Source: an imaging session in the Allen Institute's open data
# Inhibition in the visual cortex of a mouse that either works or runs

This mouse, early in its training on a visual task, divided its hour between two occupations. It sat still and worked for water, or it ran and let the rewards go by. The inhibitory neurons of its primary visual cortex followed that choice far more closely than they followed individual flashes on the screen. Four in five were quieter while the mouse was working.

Beneath this switch lay an opposition between two sets of cells. About twenty responded strongly to the striped patterns on the screen. About eighty were held down by the same patterns and became much more active when they stopped. In the 52nd minute the balance between the two abruptly flipped, and both behaved as though the screen were blank while the patterns went on flashing.

## The circuit and the experiment

Cortical inhibitory neurons fall into a few families. PV cells inhibit the cell bodies of excitatory neurons, and SST cells inhibit their dendrites. VIP cells mainly inhibit SST cells, which inhibit them in return. Further families, including neurogliaform cells, are common near the surface. In this six-month-old female all inhibitory families were targeted with the same calcium indicator, jGCaMP8s. They could therefore be watched together but not identified, and every family name attached to a group below is a guess.

The results concern 250 active cells in a 400 µm square of upper layer 2/3, at three of the eight imaged depths (115, 147 and 184 µm), sampled about 9.5 times a second. Activity is given as the percentage rise in fluorescence above baseline (ΔF/F), and differences as percentage points.

A stationary grating appeared for 250 ms every 750 ms, with grey between, 4,804 times in all. On 236 occasions it turned through a right angle, and a prompt lick then earned water; early licks postponed the change. Nineteen of these changes came with free water. This is the training stage at which gratings are first flashed, before natural images are introduced (Garrett et al., 2020, eLife). The screen was also blank for 20 seconds at each end of the session. Comparisons of running with working use the first 51 minutes, before the odd episode.

## Most inhibitory cells quieten when the mouse works

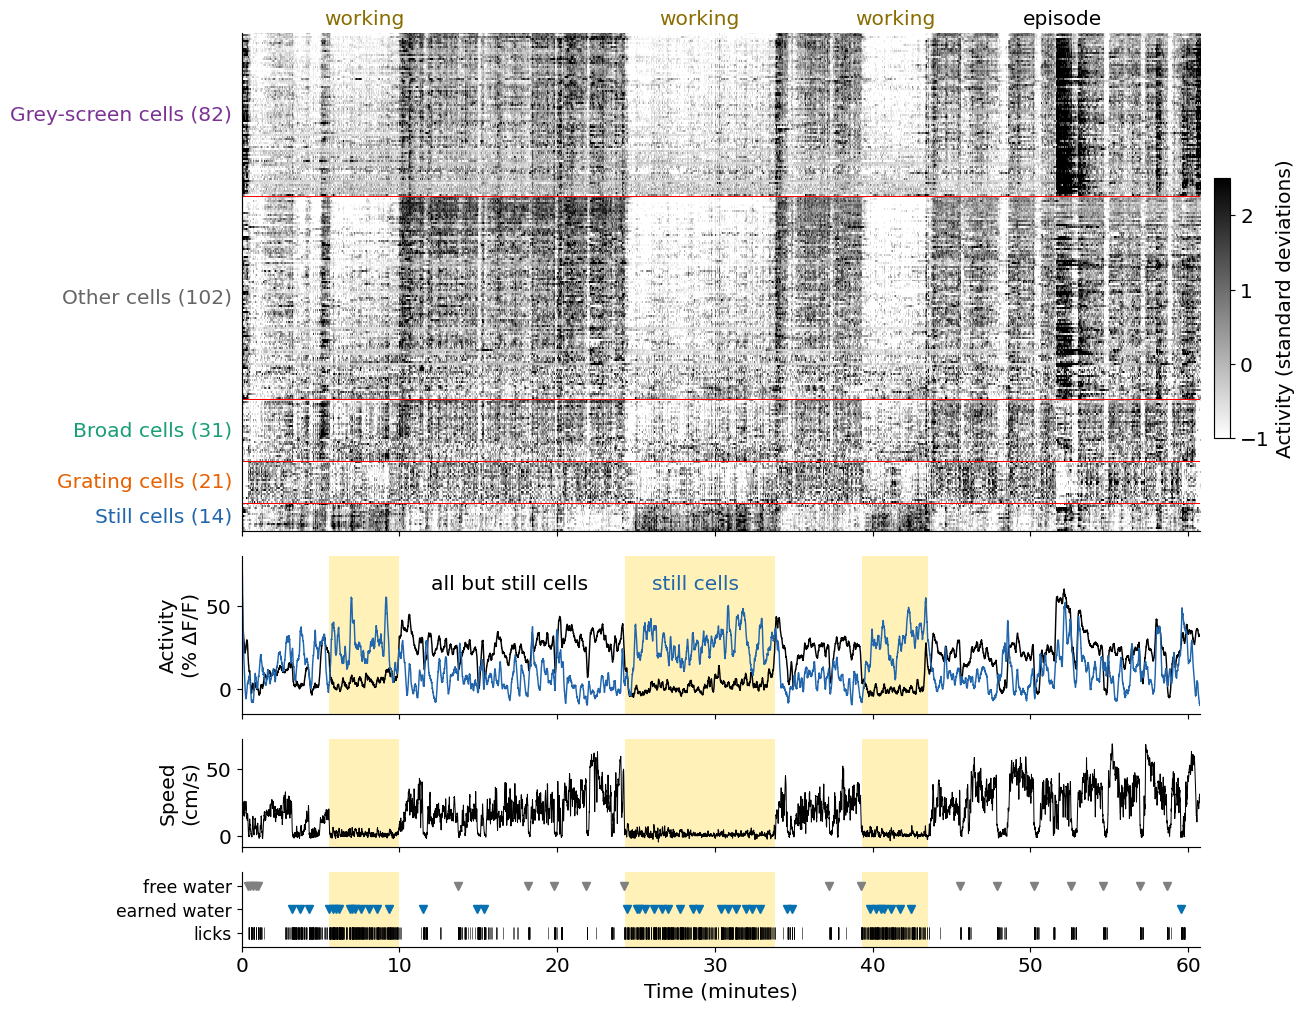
Each row of the upper panel is one cell; the groups are introduced below. The mouse had three long working spells, 18 minutes in total, and each began with a drop of water. In them it caught 33 of 36 changes. It was an impulsive worker, also licking at 45% of comparable flashes on which nothing changed. For the rest of the hour it mostly ran, and caught 10 of 181 changes.

Of the 250 cells, 207 were reliably more active during running and 15 during work. The population averaged 24% ΔF/F in running and 4% in work. The cell-by-cell pattern of differences recurred at each spell (correlations of about 0.95 with the first), which rules out slow drift. Even with all the glow of the surrounding axons and dendrites, the neuropil, subtracted, 185 cells still preferred running.

The effect resembled a switch more than a speedometer. Activity was already 23% at about 14 cm/s and only 25% at 43 cm/s. In the median cell, running predicted 12% of the moment-to-moment variation, whereas the timing and identity of the gratings predicted 1.4%. Few cells ignored the screen entirely, since 222 carried a flash-locked ripple distinct from that of their neuropil. But in 96 cells the gratings accounted for less than 1% of the variation, and ten of those were no better explained by running.

Running is known to raise the activity of VIP, SST and PV cells during visual stimulation (Pakan et al., 2016, eLife), probably through neuromodulators and increased excitatory drive. What is particular here is that the high state coincided with neglect of the task. Work, stillness and licking went together, so this session cannot show that engagement itself lowers inhibition. It does show that this mouse detected changes while most of these cells were near their lowest activity.

## A small, shallow group goes the other way, slowly

Fourteen of the 15 cells that preferred work are called still cells here; the other belongs to a visually driven group described next. They averaged 26% during work and 7% during running. Eleven lay at 115 µm and none at 184 µm. Twelve kept their preference in uncorrected fluorescence, so neuropil subtraction did not create it.

These cells were slow. When the mouse settled down to work, the broad majority fell within a few seconds, but the still cells took 5, 37 and 17 seconds in the three spells to climb halfway. They were best predicted by the last 10 to 20 seconds of locomotion, and the other groups by the last three or less. Nor were they a mirror image of the majority. From second to second they rose and fell with it, correlating at 0.49 with the grey-screen cells described below.

They therefore seem to share a fast input with their neighbours while a slower influence pushes them the opposite way. A neuromodulator that lingers after running and inhibits these particular cells would do this. Subtypes that prefer rest are known within several families, including a superficial VIP subtype (Bugeon et al., 2022, Nature). A small shift in focus with posture is a weaker explanation, because it should not lag the posture by tens of seconds.

## The flashes hold down a third of the cells

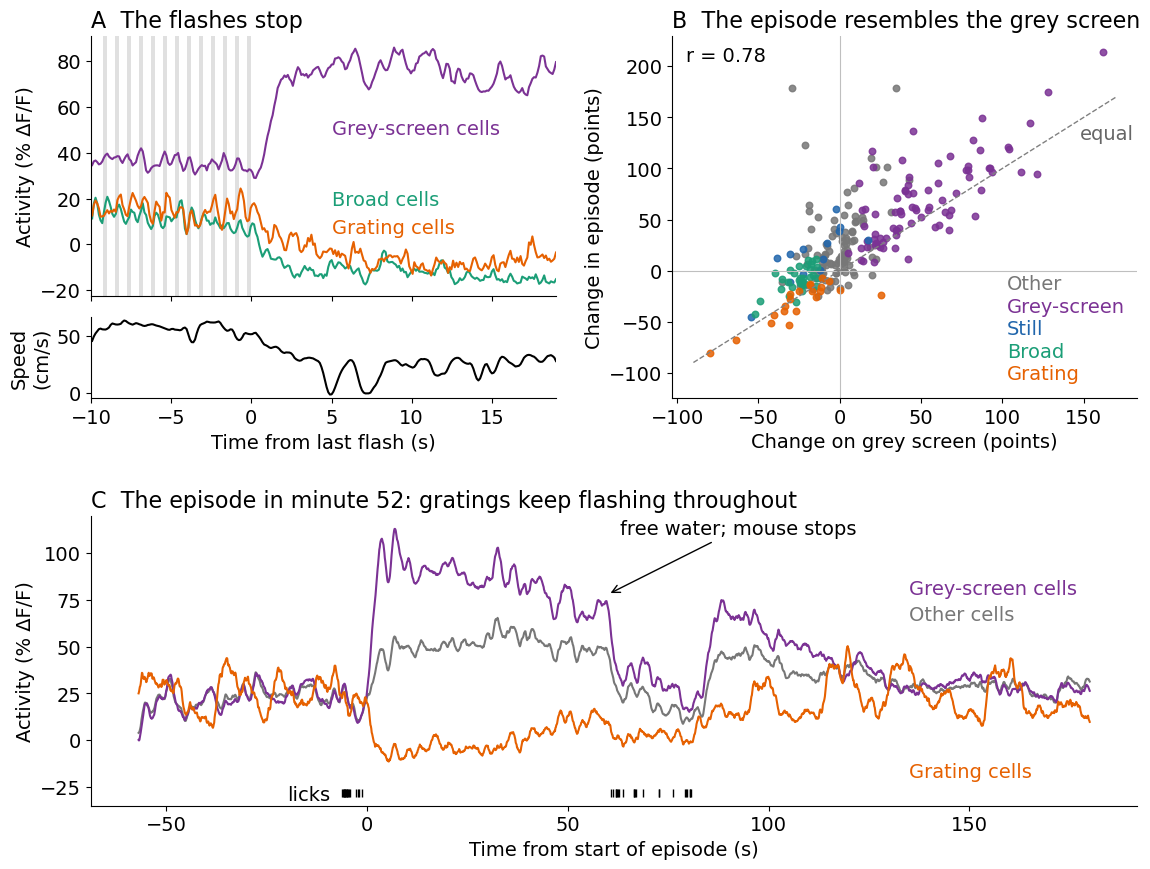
When the last grating went off, the mouse slowed from 56 to 23 cm/s and the population split (panel A). Eighty-two cells, the grey-screen cells, rose well beyond their usual fluctuation, by a median of 47 points over their level during flashes at the same running speed. This was a single event, but 78 of the 82 were also elevated during the blank period that opened the session. They made up 42% of cells at 115 µm and 18% at 184 µm.

Their release took time. It began about half a second after the last flash ended and was half complete at 1.3 seconds. The task's half-second gaps thus seem too short for these cells to escape. Each flash raised them by only 2 to 3 points, which makes them look nearly indifferent to a stimulus that was probably holding them down whenever the mouse ran.

Two visually driven groups fell when the flashes stopped. The 21 grating cells stood out by fluctuating together, and nearly the same set emerged from either half of the session. They had the strongest flash responses, about 13 points, and their activity differed between the two orientations by a median of 11 points. The 31 broad cells responded about half as strongly and differed between orientations by only 2 points. They became commoner with depth, from 5% of cells in the top plane to 21% in the bottom one. The remaining 102 cells mostly followed running. Apart from the grating cells, these groups are best seen as parts of a continuum.

Other work shows that VIP cells are suppressed by high-contrast gratings that drive SST cells (Millman et al., 2020, eLife), and by familiar flashed images, ramping up when one is omitted (Garrett et al., 2020). The natural guess is that the grey-screen cells are largely VIP cells, the grating cells are SST cells that inhibit them, and the broad cells are PV cells pooling local excitation. If so, the suppression of VIP cells by the flash train is already present at the grating stage of training.

## For a minute the circuit acted much as if the screen were blank

In the 52nd minute, just after a five-second burst of unrewarded contacts with the water spout, the grey-screen cells leapt from 22% to about 90% within a few seconds (panel C). The grating cells' flash response collapsed from 14 points to 1. All 21 grating cells fell, and 81 of the 82 grey-screen cells rose. The stimulus record shows gratings continuing as usual, and the mouse ran at an ordinary 26 cm/s. The state was strong for a minute and had faded after a little over two. A brief, weaker version came six minutes later, with no licking before it.

Cell by cell, the episode resembled the response to the real blank screen nine minutes later, with a correlation of 0.78 (panel B). None of 66 earlier stretches of running exceeded 0.45. But the episode added a general rise: the hundred or so ungrouped cells, unmoved on average by the blank screen, gained 25 points. It bore no resemblance to the pattern that separates running from work (0.06), so it was not simply more of the running state. Movement of the tissue would hardly sort cells by their visual preferences, and the match held with or without neuropil subtraction.

The mouse's behaviour changed too. Normally it slowed by about 6 cm/s at each flash, and this rhythm vanished. Yet it was not blind. It still slowed at three of four changes, and the broad cells kept more than half of their flash response.

My guess is that the mouse groomed and left its eye partly closed or smeared, lowering the contrast on the retina. No eye video was available to check this, and an internal change, such as a surge of arousal, might better explain the general rise. On the optical reading, the grating cells need strong contrast, the broad cells manage with less, and degraded input is enough to release a third of the inhibitory population.

## Missed changes were seen, and two groups adapted in opposite directions

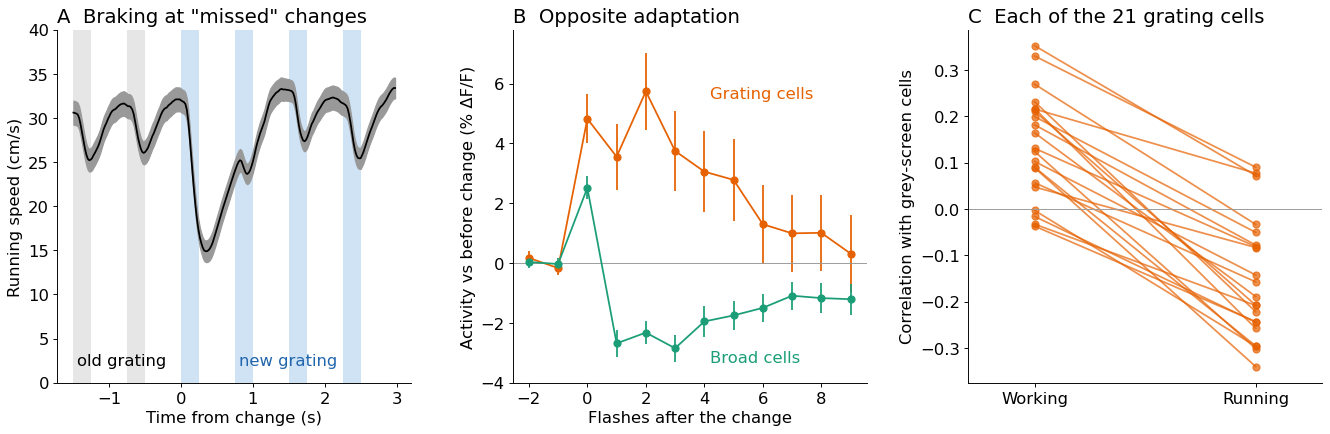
The running mouse reacted to the changes it did not report. Across 155 changes that drew no lick, its speed halved from 32 to 15 cm/s, with the trough about a third of a second after the new grating appeared (panel A; bands and error bars are standard errors). Repeats slowed it only from 31 to 25 cm/s.

The inhibitory cells registered these changes as well. Their mean flash response doubled, from 3.8 to 7.5 points, with 83 cells responding reliably more and three less. Over the first 200 ms, the extra response was similar for ignored changes during running and rewarded ones during work, 3 to 4 points in each. Rewarded changes pulled ahead only when later activity, close to the lick, was included. Larger responses went with harder braking (rank correlation 0.37), though either could cause the other. The failure to lick probably arose downstream, in the decision to act.

After the first flash the groups parted (panel B). Over the next three flashes the grating cells stayed 4.3 points above their earlier level, and then declined over about five seconds. The broad cells dropped 2.6 points below theirs and crept back. Eighteen of the 21 grating cells and 28 of the 31 broad cells went their group's way. Braking may explain part of the drop, which most other cells shared more weakly, but 1.6 points remained after changes with no net slowing.

During sustained stimulation, most SST cells are known to weaken while PV cells strengthen (Heintz et al., 2022, Nature Communications). The same arrangement would fit here. A new orientation would recruit unadapted input to the grating cells, which would suppress the broad cells until that input tired. None of this accumulated over the session. The grating cells' flash response stayed between 13 and 14 points across five running stretches spanning 50 minutes, and was lower, at 10, only after the episode.

## The grating cells oppose the rest only during running

Beyond what gratings, speed and licking predict, most cells waxed and waned together. Pairs outside the grating group correlated at 0.17 on average during running, with little decline across the field. The grating cells, grouped by their own shared fluctuation, were the exception. Of 18 cells that moved against the majority, 16 were grating cells.

Their opposition depended on state (panel C above). From second to second, the grating and grey-screen groups correlated at −0.34 during running and +0.24 during work, where chance gave about ±0.12. All 21 grating cells shifted in the same direction. The negative coupling appeared in each of three long runs, and held when the group was identified in one half of the session and measured in the other. The positive coupling during work was less dependable, ranging from 0.09 to 0.23 within single spells. A clear negative sign also requires removing slow drifts and the shared neuropil glow. With the glow left in, the values were +0.08 and +0.60, so the shift is more certain than the sign.

Mutual inhibition offers a mechanism. During work the grey-screen cells are near their lowest activity, and both groups may simply follow common input. Running would activate both enough to compete, so that one gains when the other loses. The rival is that the effective visual input fluctuates more during running, through movements of the eye or eyelid, and pushes the two groups apart without any connection between them.

## One visual preference reverses with the mouse's state

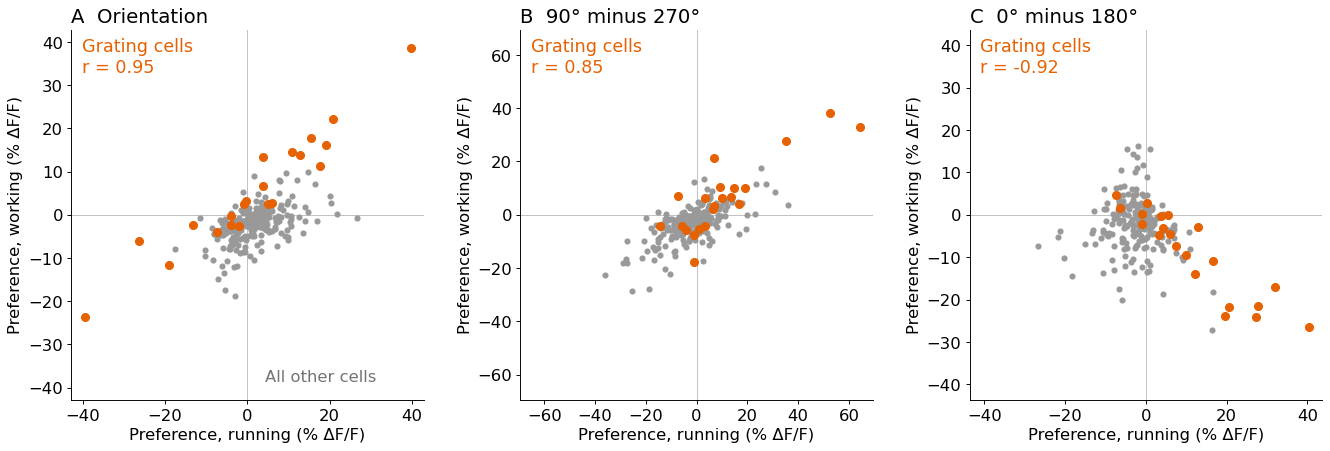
Despite the large change in overall activity, the population revealed which orientation was being flashed 97% of the time in both states, against about 50% for shuffled labels. The 21 grating cells alone did as well. This signal built up over repeats and lingered through the gaps, perhaps because calcium is slow. The readout was no better than chance on the first flash after a change, and nearly perfect from the third.

The cells also drew a distinction the task never asked for. Each orientation came in two versions, labelled 0° and 180°, or 90° and 270°. Turning a stationary grating through half a circle leaves its orientation unchanged but presumably moves its light and dark bars. Within either state, the population told 90° from 270° on at least 98% of flashes, and 0° from 180° on about 85%. In the median cell, the version mattered as much as the orientation did (4.7 against 3.6 points).

The grating cells kept their orientation preferences between running and work (correlation 0.95), and also their preferences between 90° and 270° (0.85). Their preferences between 0° and 180° reversed (−0.92). Nine of them clearly favoured 0° during running, by 23 points on average. All nine favoured 180° during work, by 18 points, and as a group they did so in each of the three spells. A readout of the population learned during running was 95% correct for 90° versus 270° during work, but only 29% correct for 0° versus 180°, well below chance. The other cells barely showed the reversal individually (−0.10), yet together they carried it too: without the grating cells the readout scored 27%.

A general change in gain cannot reverse one preference and spare the others. A change in gaze can. If the eye rests in a different position during running, displaced across the bars of one grating and along those of the other, it would exchange light for dark in the first case and alter nothing in the second. The bars in the published protocol are 12.5° wide, so the shift would need to be a sizeable part of that. This is an inference without eye tracking. It would mean that these inhibitory cells are sensitive to where the bars fall, and that an apparent change of tuning with behavioural state can begin at the eye.

## What this session adds

In this one mouse, upper-layer inhibition had two distinct controls: how strongly a cell followed running said little about how it responded to the blank screen (correlation 0.13). Running raised most cells together, and in the running mouse the flashes drove some up and held others down. Because the mouse worked mainly when still, better performance on later days could change the activity of these cells merely by changing how much it runs. Molecular identification of the groups, and a record of the eye, would test the main guesses made here.

